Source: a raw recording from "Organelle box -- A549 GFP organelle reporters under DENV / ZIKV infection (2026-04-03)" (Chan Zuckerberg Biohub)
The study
Live A549 human lung adenocarcinoma cells, each well carrying one GFP-tagged organelle marker, were imaged in 3D every 6 h on a spinning-disk confocal in two uninfected wells, one Dengue-virus well and one Zika-virus well. For this marker the archive holds 17 uninfected fields (wells A4, B4), 8 Dengue fields (C4) and 9 Zika fields (D4).

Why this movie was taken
It is one uninfected control field (well A4) for comparison with infected fields; nobody chose it for what it shows. Left: GFP-tagged RPL36, a marker for ribosomes, as a maximum projection that may not span the whole cell depth, reduced in size, gamma 0.7, brightest parts may saturate. Right: label-free phase of the same field, one plane. Scale 0.352 µm per pixel. Only 4 frames, at 0, 6, 12 and 18 h after the first; cells can move, divide or detach unseen between them. Filming began a few hours after virus was added to the infected wells. Contrast is fixed; bleaching, drift and focus are uncorrected. Fields of one well may overlap and are not independent replicates.

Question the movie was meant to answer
Without virus, what do the distribution and brightness of the RPL36 signal, and the number, shape and arrangement of cells, look like over 18 h, and does anything change?

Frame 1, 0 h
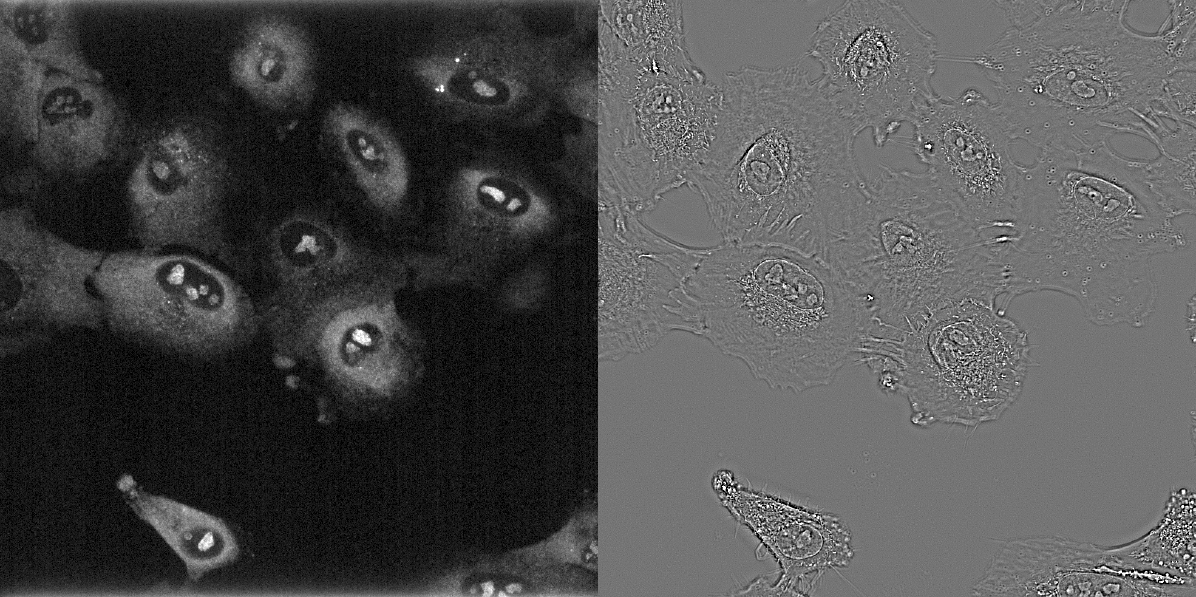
RPL36 is a protein of the large ribosomal subunit, so its GFP tag follows ribosomes from assembly to use. From other work, RPL36 made in the cytoplasm is imported into the nucleus and joins pre-ribosomal RNA in nucleoli; nearly finished large subunits then leave through nuclear pores to translate, free or on the ER. Dengue and Zika rely on ER-bound host ribosomes, so this uninfected field shows how much the marker and the cells vary without virus.

These A549 cells look to be in interphase and building ribosomes. RPL36 fills one to several compact nucleoli per nucleus, matching dense bodies in phase, while the nucleoplasm stays dark, as expected if subunits cross it quickly. The cytoplasmic pool is diffuse and strongest around the nucleus, probably because the cell is thickest and richest in ER there. Nucleolar and cytoplasmic signal differ between neighbours, which could reflect tag expression, growth state or the depth captured. A few bright cytoplasmic specks in one cell may be lysosomes or aggregates.

Most cells are flat, touching neighbours beside open substrate, which takes up about a third of the field. One cell in the open area tapers to a knobbed tip; this could be a tail being drawn in or a compact front, and one frame cannot say which. No cell is clearly rounded for mitosis.

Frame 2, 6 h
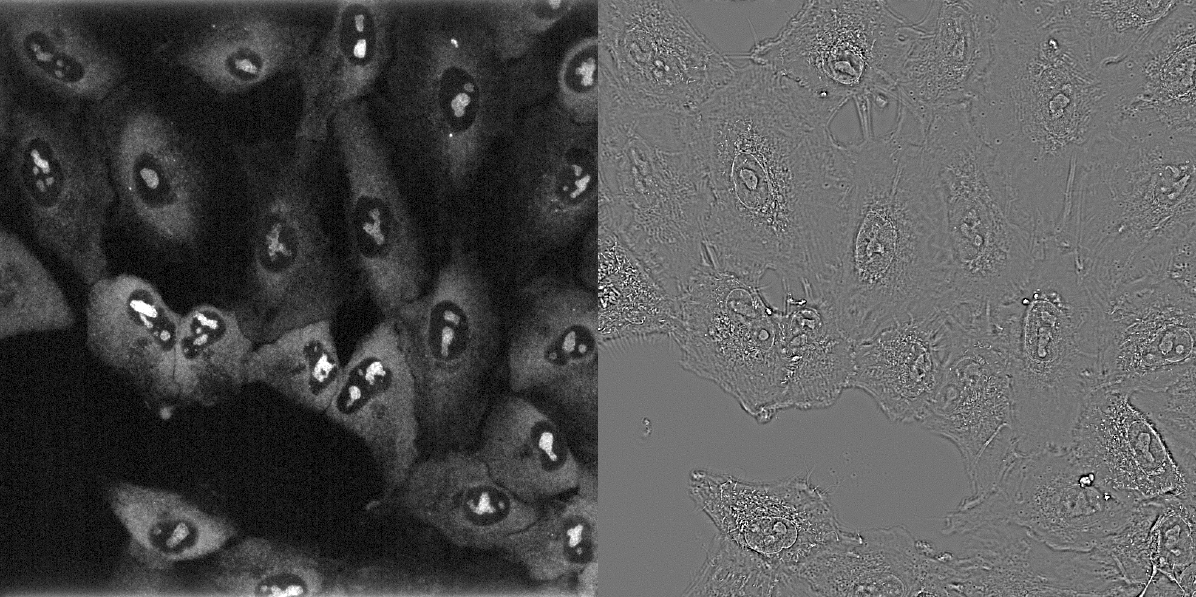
The uninfected cells are dividing and spreading, from roughly 14 visible nuclei to just over 20, and bare substrate falls from about a third of the field to about a seventh. At the left edge, a cell is probably caught in mitosis: it has drawn in to a thicker, granular body with fine fibres to the substrate, and RPL36 fills it evenly, with no outlined nucleus or nucleoli, only a faint dim patch where chromosomes could lie. That fits nucleolar and nuclear breakdown, although the field cuts the cell off.

Where two bright single cells sat at the edge of the open substrate, two pairs of smaller cells now lie side by side, each closely matched in RPL36 signal and sharing a border. They are probably daughters, but their mitoses fell between frames. A549 cells divide about every 21 h in other work [PMC4964947], so immigration probably added cells too, especially across the formerly sparse right.

The probable daughters already have bright, lobed nucleoli, so ribosome assembly has likely resumed. Nucleoli also look brighter and crisper in many neighbours, so focus or depth may contribute; increased production cannot be concluded.

The formerly isolated cell has broadened and meets neighbours. Its knob has shrunk, but its pointed end still reaches over bare substrate, about 35 µm from the nucleus as before, so a tail has not clearly been drawn in.

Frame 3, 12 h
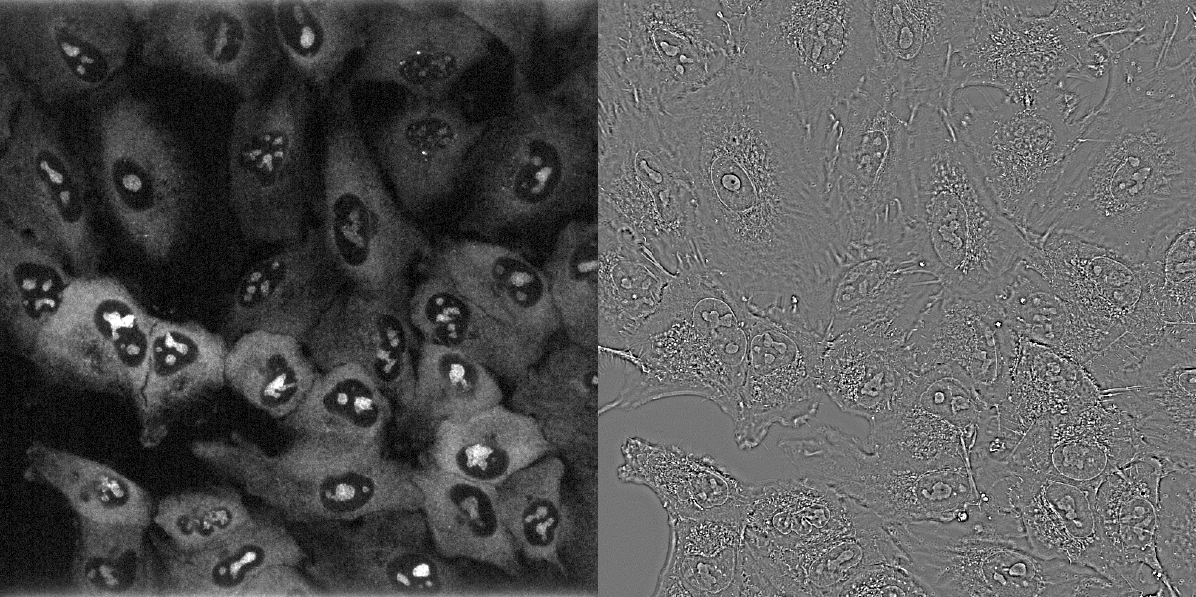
The uninfected cells become denser and close open substrate, with visible nuclei rising from just over 20 to about 30 and bare substrate shrinking to about 3% of the field. Near the upper right, a single cell carrying bright specks has apparently given way to two neighbours, still joined by a narrow neck, whose nuclei hold many small, weak nucleoli, with bright specks beside the nuclei. This fits a recent division: in other human cells, about ten nucleoli form after mitosis and fuse into fewer, larger ones over hours [PMC6879204]. Mitosis went unseen, so nucleolar stress or a different focal depth remains possible.

The left pair keeps matched signals and large, bright, lobed nucleoli, as expected if ribosome assembly continues through interphase; the other pair can be followed only tentatively. The gap below them is narrowing: the left pair extends a ruffled tip where its cells meet, a cell opposite sends out a broad protrusion, and the formerly isolated cell has apparently moved roughly 20 µm with its pointed, now ruffled end in front, so that end is acting as a front rather than a tail. Migration and division probably both contribute.

Among neighbours that can be recognised again, more nucleoli dim than brighten, and focus or depth could explain this. The nucleoplasm stays mostly dark, so RPL36 keeps its distribution.

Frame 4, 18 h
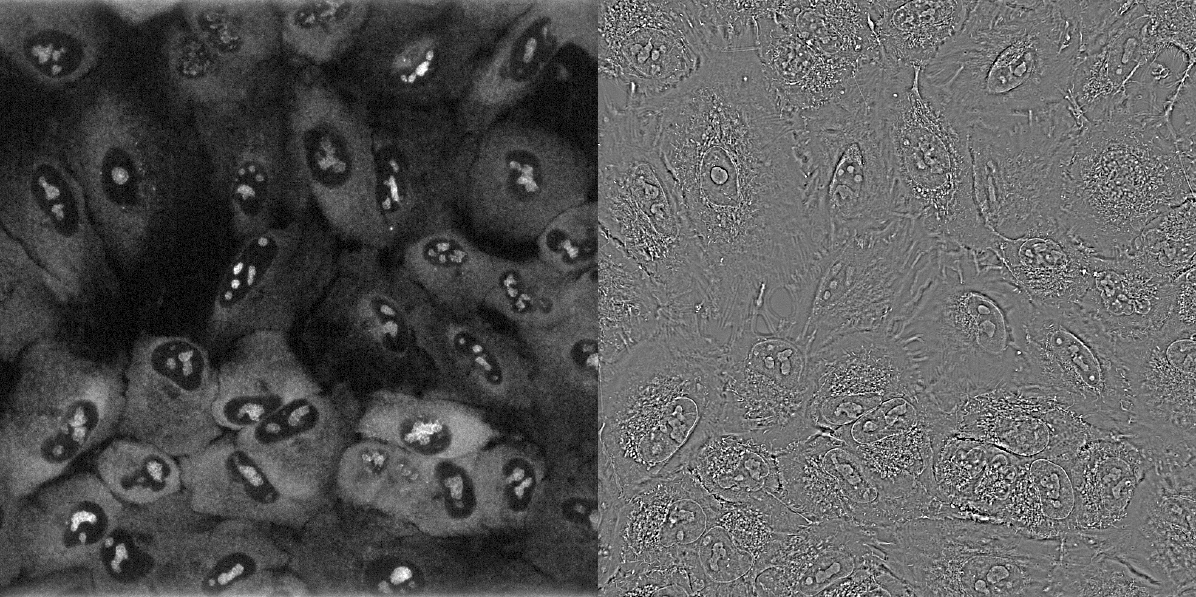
The uninfected cells have closed the open substrate at the lower left and now form a nearly continuous sheet. Cells on both sides probably crawled in and flattened: of the likely left pair, the cell with the constricted nucleus has moved down while its partner stayed nearby, so their nuclei are about 44 µm apart instead of about 21 µm, and a cell with a scalloped nucleus appears to have moved up. Visible nuclei rise only slightly, to about 33, so migration and spreading may explain most of the closure.

Division probably continues. At the top, where a single nucleus with one long nucleolus lay, two adjacent nuclei now each hold many small, weak nucleoli, as expected in young daughters, though the mitosis was not seen. Where the two speckled cells lay, two nuclei now hold larger, brighter nucleoli, and one still has a speck beside it; if they are the same cells, this supports nucleolar rebuilding after mitosis over stress.

The left pair's RPL36 signals are dimmer and its cytoplasms no longer match, perhaps because the cells have spread differently, though bleaching or focus could contribute. Other nucleoli mostly hold steady or brighten modestly. Two touching nuclei in the crowded group could belong to overlapping neighbours or a binucleate cell.

Over 18 h, the culture became denser, but ribosomes kept the same nucleolar and cytoplasmic distribution in interphase cells, with brightness varying from cell to cell.

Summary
RPL36 joins new large ribosomal subunits in nucleoli, and finished subunits leave to translate in the cytoplasm. The tag shows both pools, with little signal in the nucleoplasm between them. It reports abundance, not synthesis or export rate.

At 0 h, about 14 nuclei were visible, and the flat cells bordered open substrate covering about a third of the field. By 6 h, just over 20 were visible, bare substrate was down to about a seventh, and two matched pairs of smaller cells, probably daughters, already had bright lobed nucleoli. A cell cut off by the left edge was probably in mitosis, evenly filled with RPL36 and without an outlined nucleus. By 12 h, about 30 nuclei were visible, about 3% of the field was bare, and cells were extending into the gap. Two neighbours joined by a narrow neck held many small, weak nucleoli, probably after division. By 18 h, about 33 nuclei lay in a nearly continuous sheet; the last gap had closed, probably largely by crawling and spreading. Larger nucleoli near the former speckled pair fit nucleolar rebuilding, if they are the same cells, while a new pair at the top had many small, weak nucleoli. Most divisions were inferred, so division and immigration cannot be separated fully.

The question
Partly answered. Without virus, RPL36 kept the same nucleolar and diffuse cytoplasmic distribution in most cells in all four frames; the exceptions were the probable mitotic cell and probable young daughters. Brightness varied between cells and times: nucleoli looked brighter at 6 h than at 0 h, more recognisable nucleoli dimmed than brightened by 12 h, and the probable left pair looked dimmer at 18 h. Focus, captured depth, cell thickness, bleaching and saturation prevent reading these as changes in ribosome number. Cell density clearly rose, mostly from 0 to 12 h. Nuclei rose about 2.4-fold in 18 h, whereas the 21 h division time reported for A549 [PMC4964947] predicts about 1.8-fold, so immigration probably contributed. Most open substrate had filled by 12 h. Two other uninfected fields, one in the other well, also filled in and showed cells that look mitotic. Cells became more crowded but stayed mainly flat and attached. These few fields cannot define normal variation or show any viral effect.

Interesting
1. The matched pairs at 6 h share similar RPL36 brightness; the left pair still matches at 12 h, but its cytoplasms differ about twofold at 18 h, if identity holds. Daughters may inherit similar ribosome content or tag expression and later diverge, or spread to different thickness. Moderately sure of the early match; track divisions every 10 min and compare sisters with unrelated neighbours, using whole-cell signal and endogenous RPL36 staining.

2. Two pairs, the speckled cells at 12 h and the new pair at the top at 18 h, have fragmented, weak nucleoli. Early G1 rebuilding is likely, and another uninfected field has similar pairs, but nucleolar stress is possible. At 18 h, the crowded lower group has a further region with several weak nucleoli and little nuclear-cytoplasmic contrast; it could hold two young nuclei or lie outside the captured depth. Moderate certainty for the pairs, low for the last; use full z-stacks, a cell-cycle reporter and fibrillarin or nucleophosmin staining.

3. One cell at the upper left seems to keep a single, compact, round nucleolus from 6 to 18 h, while neighbours have several or lobed ones. It may reflect completed nucleolar fusion or lower rRNA transcription. Low certainty, since identity is inferred; test with frequent tracking and 5-ethynyluridine labelling of new rRNA.

